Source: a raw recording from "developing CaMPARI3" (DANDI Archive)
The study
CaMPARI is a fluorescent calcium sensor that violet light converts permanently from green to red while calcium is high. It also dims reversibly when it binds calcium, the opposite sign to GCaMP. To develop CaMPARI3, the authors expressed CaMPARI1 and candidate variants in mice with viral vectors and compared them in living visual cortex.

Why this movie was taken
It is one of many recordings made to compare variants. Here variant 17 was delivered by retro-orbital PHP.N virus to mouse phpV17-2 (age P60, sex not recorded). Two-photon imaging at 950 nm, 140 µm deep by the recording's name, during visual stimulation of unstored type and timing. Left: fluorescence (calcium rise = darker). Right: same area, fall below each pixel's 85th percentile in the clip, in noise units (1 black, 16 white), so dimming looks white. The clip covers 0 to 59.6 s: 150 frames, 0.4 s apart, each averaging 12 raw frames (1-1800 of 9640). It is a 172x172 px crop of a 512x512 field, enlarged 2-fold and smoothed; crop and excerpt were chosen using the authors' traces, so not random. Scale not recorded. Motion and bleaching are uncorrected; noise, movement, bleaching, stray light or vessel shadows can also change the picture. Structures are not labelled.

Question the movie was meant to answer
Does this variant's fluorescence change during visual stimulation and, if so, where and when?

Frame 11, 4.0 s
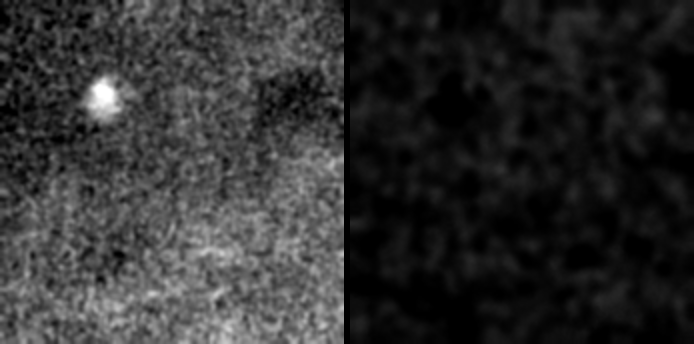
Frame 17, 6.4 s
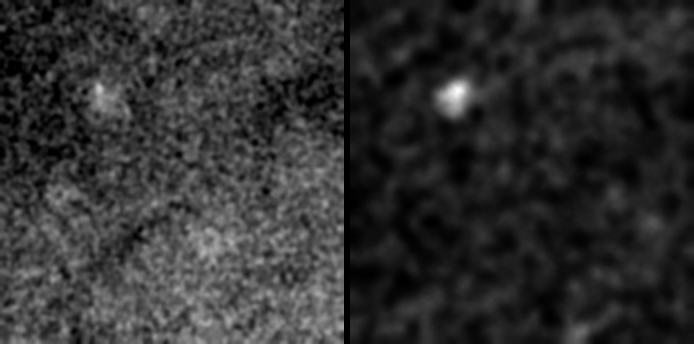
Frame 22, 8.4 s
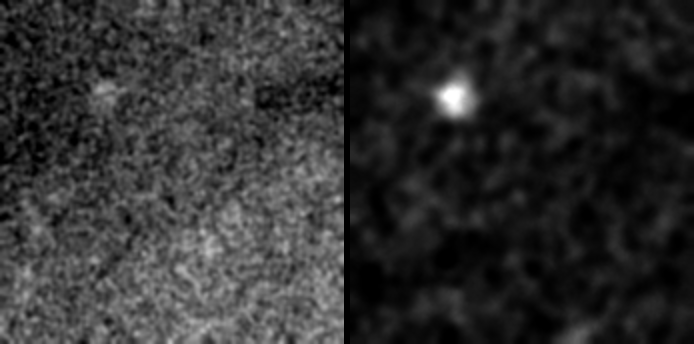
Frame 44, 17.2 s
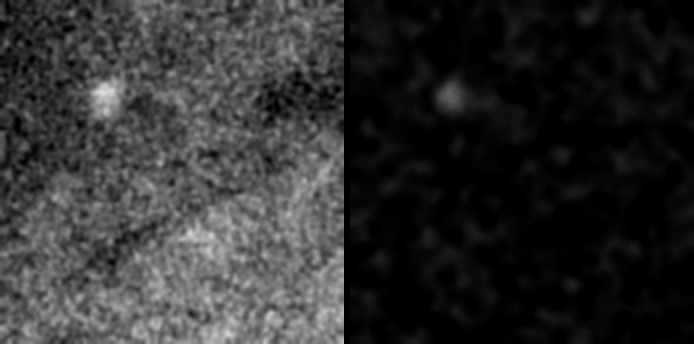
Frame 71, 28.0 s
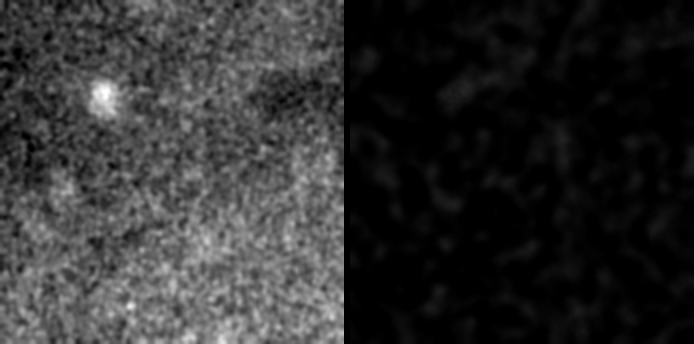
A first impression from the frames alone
The recording length fits 40 cycles of 8 s, as in five repeats of eight grating directions. Seen: dimming starts near 4, 12, 20, 28, 36, 44 and 52 s. Background: 12 raw frames last 0.4 s, so the 9640 raw frames last about 321 s, close to 40 cycles of 8 s (320 s). Inference: a design of 4 s grey then 4 s stimulus, with eight stimuli and five repeats, would fit the first onset at 4 s, the period and the total length. The notes did not use the total length. Other factorisations of 40 also fit, so this is a testable hypothesis and not a reconstruction of the protocol.

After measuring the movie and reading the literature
Eight-second rhythm fits a published grating schedule
Tissue in this mouse's visual cortex dims every 8 seconds starting 4 seconds into the recording, and late excerpts of two other recordings keep the same beat, which fits a published routine of 4 seconds of moving stripes and 4 seconds of grey shown 40 times, although only the beat itself could be seen.

What could not be tested comes first. The rest of this recording is not available, no clip reaches the 64 s needed to see a repeat, and no stimulus log is stored [2]. The same test in two movies of other variants found no beat (2 of 14 cycles, chance level) [26].

What is seen is a steady beat. In this movie the neuropil falls within 0.6 s after all seven expected onsets from 4 to 52 s [16], the soma and neuropil spectra peak at about 8 s [1], and tissue is dim for about half of each cycle [22]. Movement is negligible, and the modulation is strongest on the cell body [17].

If the beat stopped or drifted, late excerpts of equally long recordings should be out of step. Two are available for variant 17, at 231-291 and 253-313 s, and 13 of their 14 neuropil cycles fall on time. Over all four variant 17 movies (two mice) the count is 24 of 28, against 0-3 of 28 for a shifted clock [26]. A joint fit gives 240.1 frames (239.8-240.3), not the exact divisor of 241 [26]. This assumes recordings start at the same stimulus offset, and it samples only 17 of 40 cycle positions; positions 7-28 are unseen in variant 17.

Some measurements lean the other way. Soma onsets hit only 14 of 28 [26]. Late clips alone suggest 8.07-8.3 s [8, 22]. One neuropil trace loses the pattern after four cycles [16]. Dark pixels carry some of the signal, so a small light or blood-flow component of the neuropil dip is possible [17].

The explanation is ordinary. The CaMPARI1-versus-CaMPARI2 study, with the same wavelength, frame rate and frame size, used eight grating directions for 4 s, 4 or 8 s of grey, and five repeats: 40 presentations [11, 18]. The 4 + 4 s version makes 320 s. A related study used 4 + 4 s with another sensor [23]; the 4 + 8 s version [12] does not fit variant 17 [17]. Neuropil is known to follow gratings more reliably than somata [24].

So an externally timed 8-s schedule in these variant 17 recordings is supported (93%). Eight directions by five repeats is borrowed from print and untested in the pixels (85%). That gratings, calcium and direction tuning produce the dips is inference. Excerpt choice and averaging affect dip size and timing precision, but would not create a clock shared between recordings. What remains new is only that these archived files fit a known routine. The full files folded at 64 s, or the stimulus code, would decide the rest.

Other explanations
(a) Another design with 40 presentations (4x10, 10x4, 20x2). Length alone cannot exclude it; the published routine [11, 18] argues against. About 10%.
(b) 241-frame trials (40 x 241 = 9640 exactly). For: exact divisor; in the V17-2 pair the late clip lags (1.2 against 0.6 s) and that pair gives 240.4 frames. Against: the V17-3 pair gives 239.7; no bootstrap sample in either pair reached 241 [16, 26]. Assumes that recordings start at the same stimulus offset. About 3%.
(c) 4 s grating + 8 s grey, the other published version [11, 12]. Power at 12 s is 0.20-0.43 of that at 8 s in the four variant 17 movies [17]. Rejected for variant 17 only.
(d) Spontaneous anaesthesia rhythm. Against: the same phase relative to recording start in four recordings, two mice [26]. Under 2%.
(e) Movement, laser change, monitor light or blood flow. Against for the soma: little motion, modulation concentrated on cells, dips unequal [17]. For a share of the 1% neuropil signal: not excluded, because it is coherent over the field (0.90) and dark pixels carry some [17]. If monitor light contributed, the clock would still be the stimulus clock, but the calcium reading of the neuropil would weaken.
(f) Variants 10 and 7 had another schedule, or no response. A main-like neuropil waveform at half size would have been detected [22]. Equal frame count suggests the same schedule with weak responses; undecided.

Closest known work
Nearest: PMC9871923 (opened [11, 18]). Same: CaMPARI dimming in mouse V1, 950 nm, 30 frames/s, 512x512, 4 s grating + 4 or 8 s grey, 8 directions x 5 repeats. Differs: CaMPARI1 and 2 by local AAV, not variant 17 by PHP.N; no statement that recording starts with grey. Left as new: only that these archived variant 17 files fit that schedule with first onset near 4 s.
PMC10570384 (opened [23]): same grating movie with 4 + 4 s for jGCaMP7s, 4 + 8 s for photoconversion, 5 repeats. Differs: sensor, purpose.
PMC6202339 (opened [12]): CaMPARI2, 8 directions, 4 s + 8 s blank. Differs: 12-s cycle.
PMC5519560 (opened [24]): V1 neuropil follows gratings more reliably than somata; agrees with 24/28 neuropil against 14/28 soma hits here. Differs: positive-going indicators, short gratings.
PMC3777791 (possible origin of the routine, from memory): not in the collection [13], untested.

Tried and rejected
64-s fold: impossible in 59.6-s clips. Comparing amplitude order between movies instead: different cells and fields, uninformative. Period from single clips: too coarse (7.89-8.07 s) [22]; only early plus late clips narrow it. 241-frame trial and 12-s cycle: not favoured for variant 17 [17, 22, 26]. Soma onsets as the clock: too irregular in three of four movies [26]. 8-s locking in variants 10 and 7: none, with a positive control by injection [22].

Could processing have made the rhythm? Excerpts and crops were chosen for the clearest dip, which inflates dip size and favours responsive cells, but does not select a clock shared by separate recordings. Averaging 12 frames and 0.4-s smoothing limit onset precision to about half a second and cannot create an 8-s period. The 85th-percentile baseline affects only the right panel; traces came from the left. Cubic detrending removes slow drift, not an 8-s beat; the same processing gave no beat in variants 10 and 7.

